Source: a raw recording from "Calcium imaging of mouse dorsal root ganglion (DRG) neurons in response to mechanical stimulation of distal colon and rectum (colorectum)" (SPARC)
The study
The authors image dorsal root ganglion (DRG) neurons in ganglia still connected to the mouse colorectum, ex vivo in warm Krebs solution. They apply mechanical stimuli (distension, mucosal shear) and then chemical stimuli (acidic hypertonic solution, inflammatory soup) to the colorectum, to characterise the sensitivity of its afferents and locate them among the ganglia.

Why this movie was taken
It is one of many recordings made across ganglia, animals and stimuli. It shows the T13 DRG of mouse 20200206 (female, 16.7 weeks, saline group). The file name indicates mucosal shear, fluid flow along the colorectal lining. VGLUT2 sensory neurons express the calcium sensor GCaMP6f (brighter when calcium rises); widefield. Top: fluorescence as deposited, reduced in size. Bottom: the same field, aligned, showing each spot's rise over baseline relative to its surroundings (black none, white 4%), lightly smoothed. The bottom panel hides field-wide changes; focus shifts, movement or debris can light it up, and rings or crescents there are probably dust. One frame in 12 of 2100 was kept (175 frames, captioned 0 to 34.8 s), so brief events can be missed. Stimulus onset is not recorded; scale is unknown, and the record's pixel size and frame rate do not fit this file.

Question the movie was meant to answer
Do any neurons in this ganglion change calcium during mucosal shear of the colorectum, and if so which and when?

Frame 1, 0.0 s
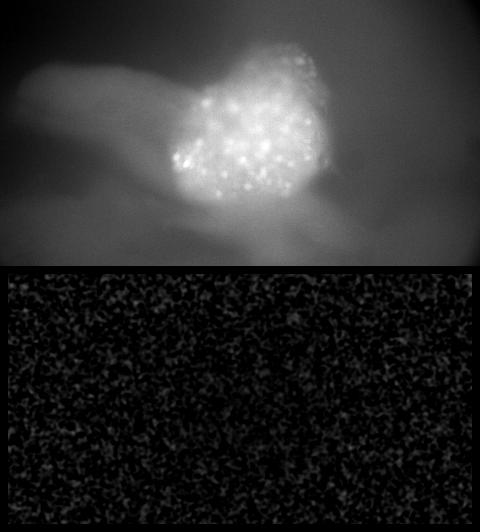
The T13 ganglion houses the cell bodies of sensory neurons whose single axon splits, with one branch running to peripheral tissue and the other to the spinal cord. In mouse, ganglia around this level receive colorectal afferents through the lumbar splanchnic nerves, but those neurons are a small minority among cells serving skin, muscle and other viscera. Mucosal shear should open mechanically gated channels in endings near the colorectal lining; if spikes follow and invade the soma, voltage-gated calcium channels open and GCaMP6f brightens within a fraction of a second, then fades over about a second. The recording asks which somata, if any, do this.

At this moment the ganglion looks quiet. Dozens of VGLUT2 somata stand out as bright spots, clustered at one edge and scattered over the surface, above a haze from deeper, unfocused cells; the paler band leaving the ganglion is probably its root or nerve. Steady brightness alone cannot identify active cells, since it mixes sensor expression, resting calcium, depth and perhaps cell health. The rise-over-baseline map shows only fine grain, with a faint patch near the ganglion's upper lobe too weak to call a response. Whether shear has begun is unknown.

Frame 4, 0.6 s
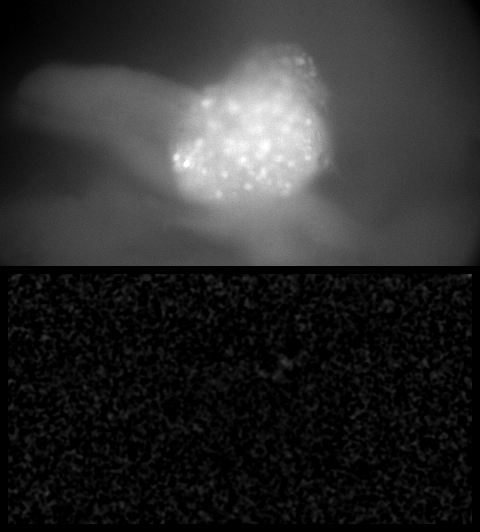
One deep neuron may be starting to fire while the rest of the ganglion stays quiet. Where the upper lobe meets the main body, among blurred and probably deeper somata, a patch a little wider than a focused soma begins as a trace at 0.4 s and is clear by 0.6 s, at roughly 1% over baseline. A spike or short burst letting calcium into one cell, softened by scattering in the tissue above it, would look like this. The tissue barely moves, and brightness here is so even that a small sideways shift could not make a 1% rise; a focus change is harder to exclude. If spikes caused it, GCaMP6f should now peak and decay at the same place within a second or two.

The bright VGLUT2 cell bodies, including the edge cluster, keep their pattern and relative brightness. The weak point near the tip of the upper lobe is slightly dimmer but still there, so it behaves more like a fixed feature than a brief response. Silence in the other cells cannot be read as insensitivity to shear, because flow may not have started.

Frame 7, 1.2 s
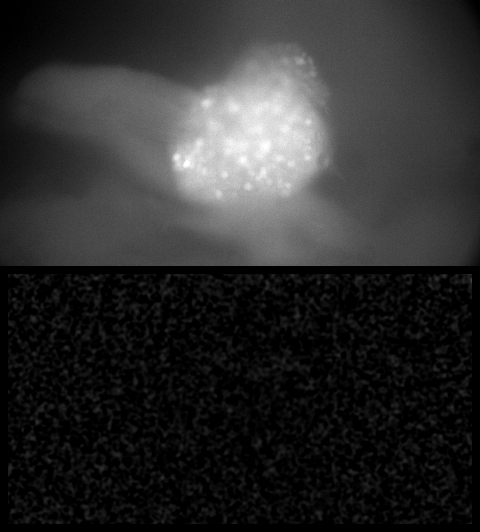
The neuron where the upper lobe meets the main body has probably completed one brief calcium transient. Its rise peaks at 0.8 s, falls by 1.0 s and is nearly lost at 1.2 s. A fast rise followed by decay within about half a second suits a spike or a few spikes in one soma, with GCaMP6f dimming as calcium is pumped out and buffered; in related DRG recordings the sensor returned to baseline in 1 to 2 s (PMC6513768). The rise is only about 1%, probably because haze from other cells dilutes a deep soma. Sideways tissue movement is a poor explanation, since the ganglion shifts hardly at all. Other recordings of this ganglion, under shear and probably distension, show similar flashes at this same place, which favours a neuron firing now and then whatever the stimulus.

The sharply focused VGLUT2 somata, including the bright edge cluster, show no rise. Most DRG neurons are normally silent at rest, and without a known flow onset this single transient cannot be tied to shear.

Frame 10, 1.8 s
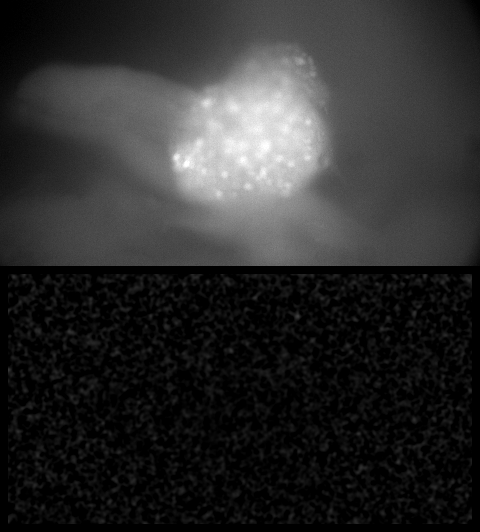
The ganglion has returned to rest: the VGLUT2 somata in the bright edge cluster and across the main body hold their brightness, with no new GCaMP6f rise above the grain. The neuron where the upper lobe meets the main body is silent from 1.4 to 1.8 s. This does not weaken the case for a transient there, because a cell that fires one short burst should be quiet again once its calcium is cleared.

The faint point near the tip of the upper lobe is clearer than at 0.6 to 1.2 s, but it is the same point that has been present since the recording began. A cell firing at a low, steady rate could hold calcium slightly raised this way. However, the point stays near 1% without a rise and decay of its own, on a small, sharply focused soma, where a lasting difference in focus or slow bleaching of a bright cell would also leave a steady point. A clear rise and decay centred on one soma would favour a neuron. Nothing yet shows a response to shear.

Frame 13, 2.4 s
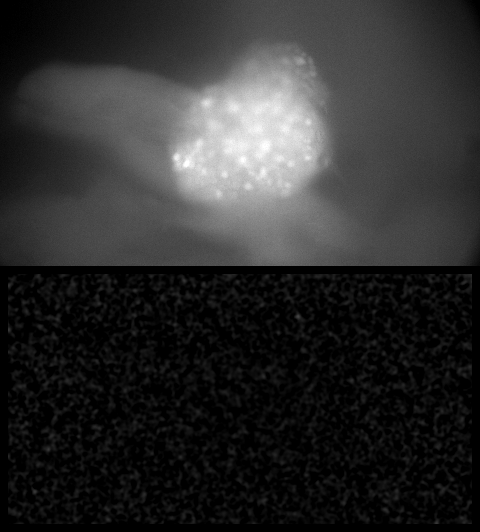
The ganglion stays at rest through 2.4 s: no VGLUT2 soma in the edge cluster or main body shows a GCaMP6f rise clearly above the grain, and the neuron where the upper lobe meets the main body remains silent.

The faint point near the tip of the upper lobe has now lasted for all 2.4 s of the recording without a clear peak. After a single short burst, GCaMP6f should be visibly dimming by now, so a neuron here would need to keep firing slowly or hold its calcium slightly raised. Some DRG neurons do fire without a stimulus, but a flat signal near 1% that was already there in the first frame fits a lasting focus difference, or a bright soma not yet faded by the illumination, at least as well. Its persistence argues against random noise, not for a neuron, and nothing yet links it to shear.

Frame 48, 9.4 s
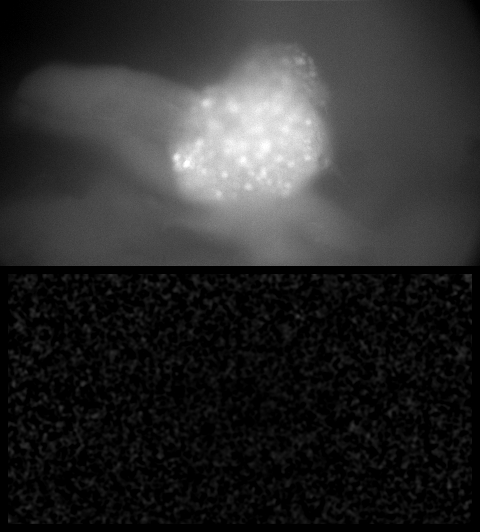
One neuron toward the margin opposite the upper lobe probably fired during this interval, while the rest of the ganglion stayed at rest. A compact, soma-sized rise there is weak from about 3.0 s, peaks near 4.2 s at about 1% over baseline and is lost by 5 s. The slow build-up and quicker fall suit a few spikes whose calcium adds up and is then cleared. Tissue movement is an unlikely cause, because the ganglion holds still and the brightness around this site is smooth.

Between 7.0 and 9.4 s no soma in the edge cluster or main body shows a lasting rise, so strong sustained activity in the focused cells is unlikely. The faint point near the tip of the upper lobe is still there and wavers with the grain, so it remains a steady feature without the rise and decay expected of firing.

Few responders would not be surprising even under flow: mucosal endings make up only about 4% of mechanosensitive splanchnic afferents in mouse, against about 25% in the pelvic nerve (PMC6288476). Whether flow has begun remains unknown.

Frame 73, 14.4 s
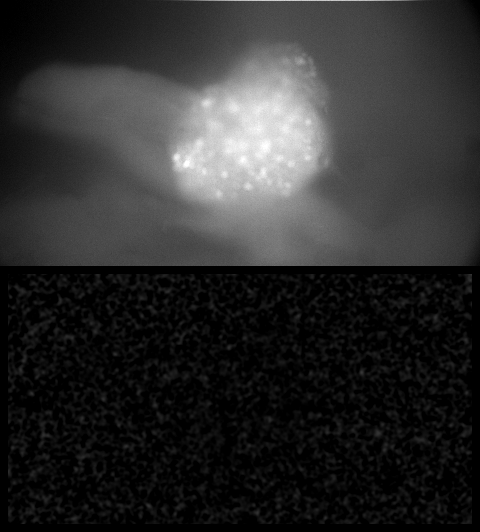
A neuron in the middle of the main body has begun to admit calcium. A compact, soma-sized rise appears there at 12.8 s, reaches about 0.6% over baseline by 13.0 s and is still weakly present at 14.4 s. GCaMP6f would have dimmed within a second or two of one short burst, so this cell is probably firing slowly and repeatedly. It lies in a dimmer gap between bright VGLUT2 somata, and is probably a deeper neighbour of theirs.

The neuron where the upper lobe meets the main body also shows a second brief rise, clearest at 13.6 to 13.8 s and weak by 14.0 s. It overlaps the place that brightened at 0.6 to 0.8 s, so the same blurred, deep cell has probably fired again.

The edge cluster and other focused somata keep their relative brightness, so activity is confined to a few cells. The faint point near the tip of the upper lobe is slowly losing strength, more like gradual bleaching or focus drift than spiking. Whether any of this follows flow in the colorectum cannot be told.

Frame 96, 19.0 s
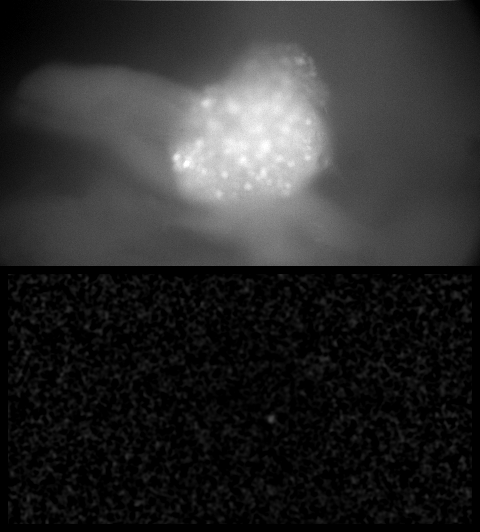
The neuron in the middle of the main body becomes clearly active. Its calcium, weakly raised at 14.4 s, stays low until about 15.6 s, climbs from 16 s, peaks at 17.8 s at about 2% over baseline, and falls to about half of that by 19.0 s. GCaMP6f decays within 1 to 2 s of a single spike, so a climb lasting about 2 s suggests spikes arriving faster than calcium can be cleared, then a slower rate. The rise is centred in a dimmer gap between bright VGLUT2 somata, so it probably comes from a deeper neighbour rather than a bright cell itself, with haze diluting its signal.

Tissue movement does not explain it: the rise is a single compact spot without a dark partner, the ganglion moves far too little, and equally sharp somata, including the edge cluster, stay dark. A second site, near the ganglion margin on the side away from the edge cluster, flickers weakly at about 15.2 s, perhaps one brief burst.

Such selective activity would suit a rare colorectal afferent, but mucosal afferents usually answer with a brief burst (PMC6288476), and without a known flow onset, spontaneous firing fits as well.

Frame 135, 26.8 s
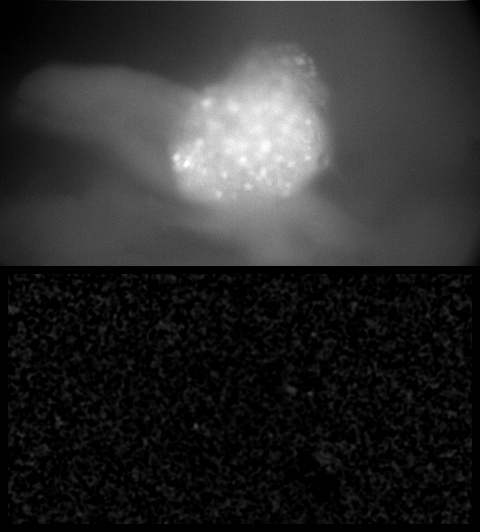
The neuron in the middle of the main body fires in waves before it quietens. Its calcium recovers slightly at about 19.6 s, drops to a low near 21.2 s, rises again to about half its earlier peak at 23.0 s, and is weak by 26.8 s. Changing spike rate, with clearance between bouts, would explain this, although passing debris may deepen the brief dip near 24.8 s.

Other cells are active briefly. The neuron opposite the upper lobe rises at about 22.4 s for under a second. A broad, soma-sized site near the margin away from the edge cluster rises at 24.6 s and again at 26.6 s, each time fading in under 2 s, as short bursts would. The site where the upper lobe meets the main body rises near 23.2 s and 25.6 s, but the later rise lies beside debris and is less secure. A sharp point near the far margin is raised from about 23 s; it is narrower than a soma and stays doubtful. A small rise beside the edge cluster starts near 26.2 s.

Dark patches cross many cells from about 23.6 s to 27 s. They are probably debris drifting overhead, not falling calcium, and do not show that flow has begun in the colorectum.

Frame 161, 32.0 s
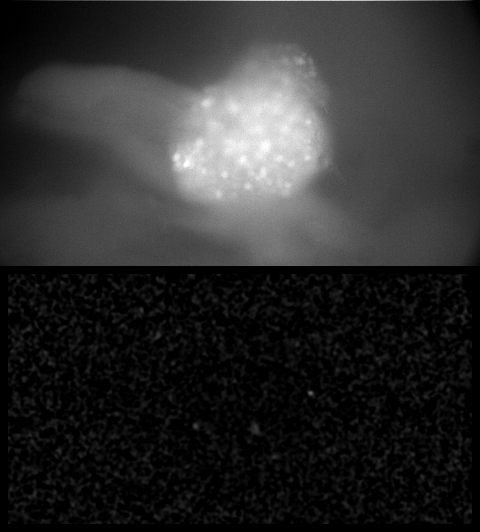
Different neurons take their turn as the mid-body cell falls silent. The broad site near the margin away from the edge cluster makes a third brief rise at 28.2 s and is gone by 28.8 s, after the debris has left, which favours a neuron firing short bursts. The small site beside the edge cluster stays raised until about 27.8 s and brightens again at 31.8 to 32.0 s in the same place, so it may be a real cell, though it is weak.

The sharp point near the far margin strengthens at 28.8 s and then holds nearly level through 32.0 s. It sits at the edge of a small focused VGLUT2 soma and is narrower than a soma. A small, sharply focused cell firing tonically could do this, but so could a slow focus change; the ganglion's sideways movement is too small. A weak point at a steep edge in the upper lobe wavers throughout, is clearest at 30.4 s and fades by 32.0 s.

A new soma-sized rise begins in the middle of the main body, a trace at 31.6 s and clear at 32.0 s. It lies about two soma widths from the earlier active cell, whose site stays dark, so it is probably another neuron. Nothing ties any of these to shear.

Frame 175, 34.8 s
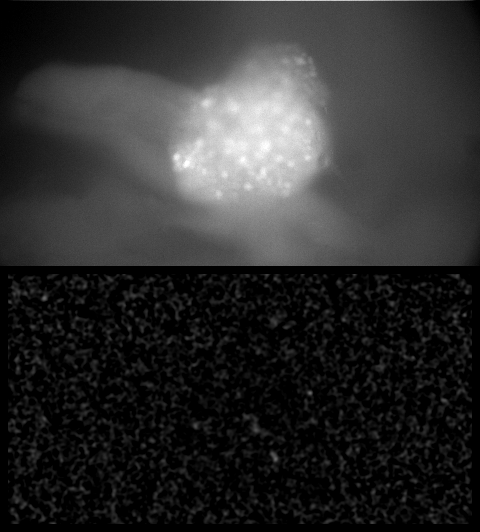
Two neurons now show the clearest late activity, while most VGLUT2 somata stay silent. The new mid-body rise is weak from 32.0 to about 33.0 s, climbs steeply to its peak at 34.0 s, at about 2% over baseline, and has lost nearly half by 34.8 s. Such a build-up suits repeated spikes whose calcium adds up. The cell active near 17 s lies about two soma widths away and stays dark, so this is a different neuron.

The neuron toward the margin opposite the upper lobe is near baseline at 32.4 s, peaks at 33.2 s, falls to about a quarter by 34.2 s, then rises again at 34.6 to 34.8 s. Its fast rise and slower decay are among the most GCaMP6f-like in the recording, and fit one short burst followed by another. The small rise beside the edge cluster fades by 33.2 s. The sharp point near the far margin strengthens to its highest at 34.2 s, so focus drift or tonic firing both remain possible there.

Their different timing argues against one shared movement. The final frame is grainier, but the second burst is already visible before it. Without a known flow onset, shear responses and spontaneous firing cannot be separated.

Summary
The ganglion's VGLUT2 sensory neurons relay peripheral signals toward the spinal cord. When spikes invade a soma, calcium enters and GCaMP6f brightens, then dims as calcium is cleared. Most somata stayed silent throughout, but a few showed small rises of about 1 to 2% at fixed, compact places.

One mid-ganglion neuron was raised from 12.8 s to about 27 s. It peaked at 17.8 s, dropped to a low near 21 s and rose again at 23.0 s, as repeated firing that waxed and waned would do. A second mid-ganglion cell, about two soma widths away, rose from 31.6 s and peaked at 34.0 s. Three others gave brief transients: one where the upper lobe meets the main body (0.8, 13.6 and probably 23.2 s), one opposite the upper lobe (4.2, 22.4, 33.2 s and again at the end), and one near the far margin (weakly at 15.2 s, then 24.6, 26.6 and 28.2 s).

Weaker evidence comes from a small site beside the edge cluster and a sharp point near the far margin, raised from about 23 s. A point at the tip of the upper lobe faded slowly from the first frame, which suits bleaching or focus drift. Debris crossed the ganglion from about 23.6 to 27 s.

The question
The movie answers this partly. About five neurons probably changed calcium, at the times above; the two mid-ganglion cells are best supported. The ganglion moved far too little sideways to make these rises, and equally sharp somata stayed dark, though focus changes are not fully excluded. Whether shear caused them cannot be told, because flow onset is unknown, and the evidence leans away from a shear-specific response. The cell at the upper lobe junction and the one near the far margin flash in the same way in the other recordings of this ganglion, including two probably made during distension. The first mid-ganglion site was fading at the start of one of those, and the second was strongly raised in the other. Mucosal afferents are rare in the splanchnic supply, usually silent at rest, answer with a brief burst and ignore distension (PMC6288476). Silence elsewhere does not prove insensitivity, since deep or brief responses may be missed.

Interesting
1. The first mid-ganglion neuron waxes and wanes over about 14 s, if the captioned times are right. It could reflect ongoing spontaneous bursting, slowly adapting input, or, if it serves colorectal muscle, contractions pulling on its endings. I am confident of the waves, but not of their cause. Recording colorectal pressure and flow alongside calcium, then blocking contractions with nifedipine in the colorectal bath alone, would separate these.

2. Some cells flash briefly and irregularly across recordings with different stimuli. This suggests background firing: in other work about 4% of DRG neurons in anesthetized mice and 14% in awake mice showed spontaneous calcium transients (PMC6625980). I am fairly confident that they are neurons, and moderately that the firing is spontaneous. A long recording without stimulation, then one with the peripheral nerve blocked, would test where the spikes arise.

3. Two nearby mid-ganglion somata are active at different times, about 13 to 27 s and 32 to 35 s. I am confident that they are separate cells. Independent firing is the simplest reading. Coupling through satellite glia is less likely in this saline-treated mouse: colonic inflammation raises glial coupling (PMC4602093), and dye coupling between neurons and glia was absent at 3 months and appeared from 8 months of age (PMC9916822). Confocal imaging, repeated timed shear and gap-junction blockers would test this.

